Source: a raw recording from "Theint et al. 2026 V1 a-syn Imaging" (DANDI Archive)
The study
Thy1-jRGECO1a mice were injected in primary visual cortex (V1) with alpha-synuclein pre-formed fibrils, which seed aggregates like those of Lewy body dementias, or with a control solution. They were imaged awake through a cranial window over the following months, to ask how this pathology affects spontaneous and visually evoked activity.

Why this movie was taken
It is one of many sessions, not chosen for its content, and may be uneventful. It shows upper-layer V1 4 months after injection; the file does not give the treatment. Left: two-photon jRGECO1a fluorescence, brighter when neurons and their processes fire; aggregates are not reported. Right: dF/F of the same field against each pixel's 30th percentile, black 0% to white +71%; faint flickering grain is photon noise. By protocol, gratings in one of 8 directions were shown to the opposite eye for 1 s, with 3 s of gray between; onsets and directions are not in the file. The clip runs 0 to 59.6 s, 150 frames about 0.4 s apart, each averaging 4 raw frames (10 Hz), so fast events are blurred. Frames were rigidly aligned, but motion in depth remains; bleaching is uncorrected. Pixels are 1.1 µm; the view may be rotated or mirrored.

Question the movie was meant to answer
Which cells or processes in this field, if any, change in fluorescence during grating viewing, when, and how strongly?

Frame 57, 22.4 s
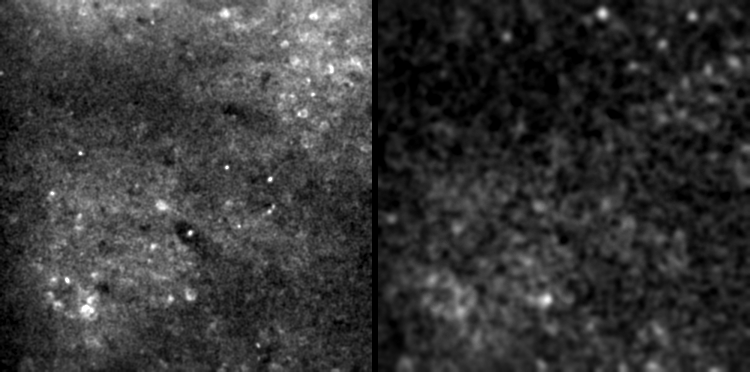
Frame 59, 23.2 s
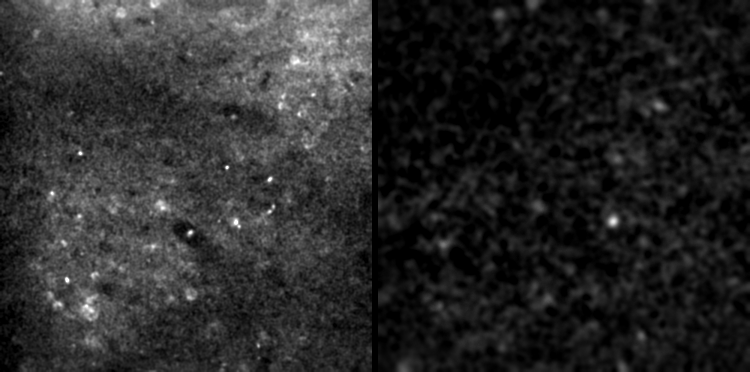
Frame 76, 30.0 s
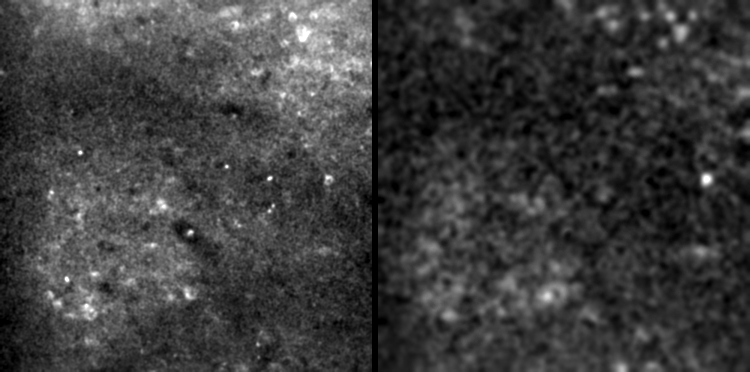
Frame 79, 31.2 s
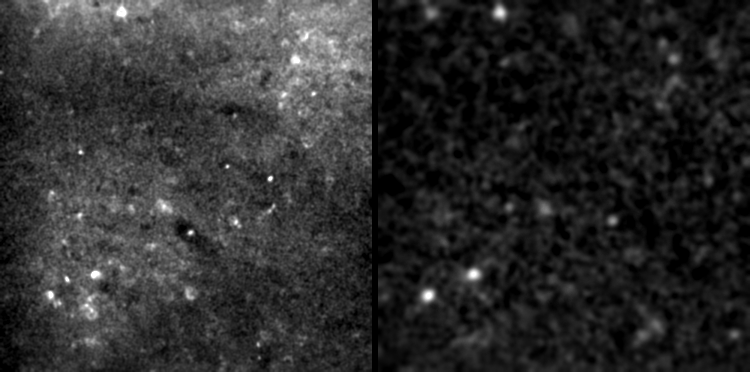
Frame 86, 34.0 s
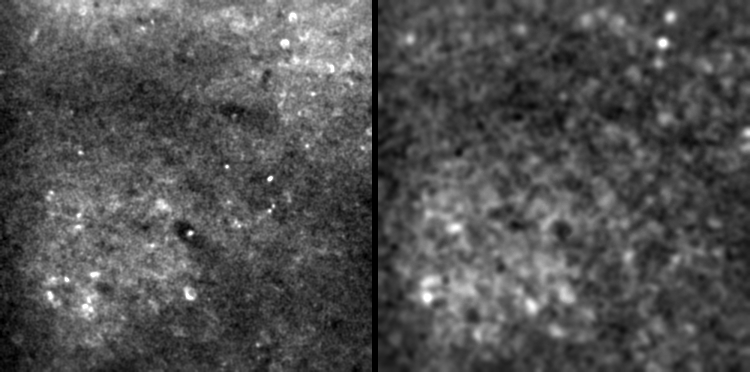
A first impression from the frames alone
Outer-edge neurons fire mostly between beats, opposite to a close neighbour. Seen: one outer-edge body is lit at 23.6, 36.8–37.2, 40.8, 47.6, 49.2 and 52.4 s, and an adjacent one at 20.4, 25.2 and 28.8 s; both seem raised at 56.0 s. All fall about 1.6–3.2 s after a neuropil beat. The nearby cluster neuron fires at 6, 10, 18, 38 and 42 s, on the beat, and at 38–42.4 s the two types alternate. Exceptions exist: an outer-edge body is also bright at 30.4–31.2 and 34.0 s. Inference: these may be cells suppressed by gratings, responding to their end, or active during gray, rather than cells that ignore the rhythm as the summary says. Grating suppression and offset responses are known in V1.

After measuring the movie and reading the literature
One neuron fires mostly between gratings, another does not
In a mouse shown gratings every four seconds, one visual-cortex neuron tended to brighten in the pause after each inferred grating, opposite to a nearby neuron, but the evidence for that one cell is modest and a second cell said to do the same did not.

What is missing comes first. Grating onsets are not in the file, so nothing could be aligned to stimulus start or end, and only 60 of 150 s were available. A selection-corrected test of the main cell does not reach significance.

The first reader saw two neurons firing between neuropil beats, opposite to a near neighbour. One of the two fits, modestly. The beat is probably the grating: cluster neuropil repeats every 4.05 s, near-4-s peaks appear in nearly all regions of the four other grating movies (one region of rec_16236296 peaks at 6.1 s), and the spontaneous movie lacks them. Neighbour C follows it in every test (p=0.0002).

Cell A tends to do the opposite. Nine of 13 onsets come 1.6-2.4 s after the beat, its mean signal falls to 6% about a second after the beat and reaches 28% at 2.4 s, and it opposes C (r=-0.31). The second half of the cycle is brighter in 11 of 14 cycles. Against this, locking is p=0.028 with neuropil subtraction, about 0.056 after allowing for two chosen cells, and 0.12 without subtraction. Even cycles give p=0.024, odd cycles 0.35. Dropping pairs of neighbouring cycles moves p between 0.001 and 0.20, and removing the long 30-34 s bout, which I first leaned on, is simply the most favourable choice. Chance plus selection of a striking cell therefore stands at 30-35%.

Cell B does not fit. Its listed flashes exist, but five of 14 onsets are on the beat and it has no four-second preference (p=0.35-0.60). A two-second component (p=0.006) hints at responses at both phases; it was found after looking.

Delayed cells as a group are firmer than A. Here 8 of 36 phase-locked cells lag, against at most 3 after shuffling cycles; other grating movies give 18/50, 8/20, 6/59 and 2/19, each above its shuffle maximum though barely in the last two, and the spontaneous movie 0/6. In split halves, delayed cells stayed delayed in 31 of 36 picks across the five grating movies, but only two picks came from this movie. A is not one of the eight. These are other cells; A and B were not found in another session.

Post-grating activity is what is seen; OFF response, release from suppression and trial-locked arousal are untested. Such neurons are established in V1. The nearest paper opened, PMC4537103, describes late reactivation after brief flashes in the same neurons as the early response. The source paper could not be read, and treatment is unknown. This is ordinary V1 physiology, partly noticed and over-extended to a second cell.

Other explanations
1. A fires in spontaneous bouts that happen to suit the rhythm, plus selection of a striking cell (30-35%). For: raw p=0.12-0.18, odd cycles p=0.35, drop tests up to 0.20, sustained 30-34 s bout across a beat, slow spectral peak. Against: run of onsets at one phase, 11/14 cycles, A-C below all shifts.
2. Neuropil subtraction makes or strengthens antiphase (about 5% for A's sign). For: p improves with the coefficient (0.12 to 0.014). Against: 11/14 cycles without subtraction; transients up to about 75%; population counts require both raw and subtracted tests.
3. Trial-locked arousal, pupil or movement (5-10%, can overlap). No behaviour data; the image match dips slightly just after the beat (0.887 versus about 0.90).
4. Motion (<3%): residual lateral shift 0 px in all frames, image match versus A r=-0.07; depth not measured directly.
5. B responds both on and half a cycle after the beat: suggestive, post hoc.
6. Alpha-synuclein: untestable.

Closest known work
PMC4537103 (opened, passages): nearest. Grating flashes of 17-50 ms in awake mouse V1 layer 2/3 cause early and then late responses, the late one peaking about 0.4-2.0 s. Same: activity after the stimulus for about 2 s. Differs: early and late responses occur in the same neurons, and late LFP was not evident for flashes over 200 ms, so a 1 s grating is not covered; it names the OFF response as well known and separate. Left as new: only this example in this preparation.
PMC5519560 (opened, passages): gratings drive neuropil, supporting its use as a clock; no antiphase cells in the passages.
PMC7092962 (opened, passages): grating-responsive fraction in V1; no OFF cells in the passages.
PMC8643497 (opened, passages): alpha-synuclein seeding and cortical imaging; only references matched.
PMC5289925 and PMC13585280 (opened): no relevant match.
That some V1 neurons are grating-suppressed or OFF-responding is established knowledge, not a tool result.

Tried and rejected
B as an off-beat cell: rejected. D (95,275), also lit at 30-34 s: no locking (p=0.58-0.97). Excluding A's 30-34 s bout as the main evidence: rejected as the most favourable exclusion. Lateral motion: rejected. Matching fields of mouse 13: failed (peak z 5.6-8.0). Neuropil as beat reference: locked in main, rec_16235780 and rec_16235890, but onset not significant in rec_16235784 (p=0.19) and rec_16236296 (p=0.28), so the phase of the main group of locked cells was the reference, which is data-chosen. In rec_16235780 delayed lags of 2.3-2.7 s could equally be early by 1.3-1.7 s. Processing: 4-frame averaging limits timing to 0.4 s and cannot create a 4 s rhythm; the percentile baseline and 60 s excerpt do not create antiphase, but 15 cycles from 40% of the session can mislead; display clipping affects 0.03% of pixel values.

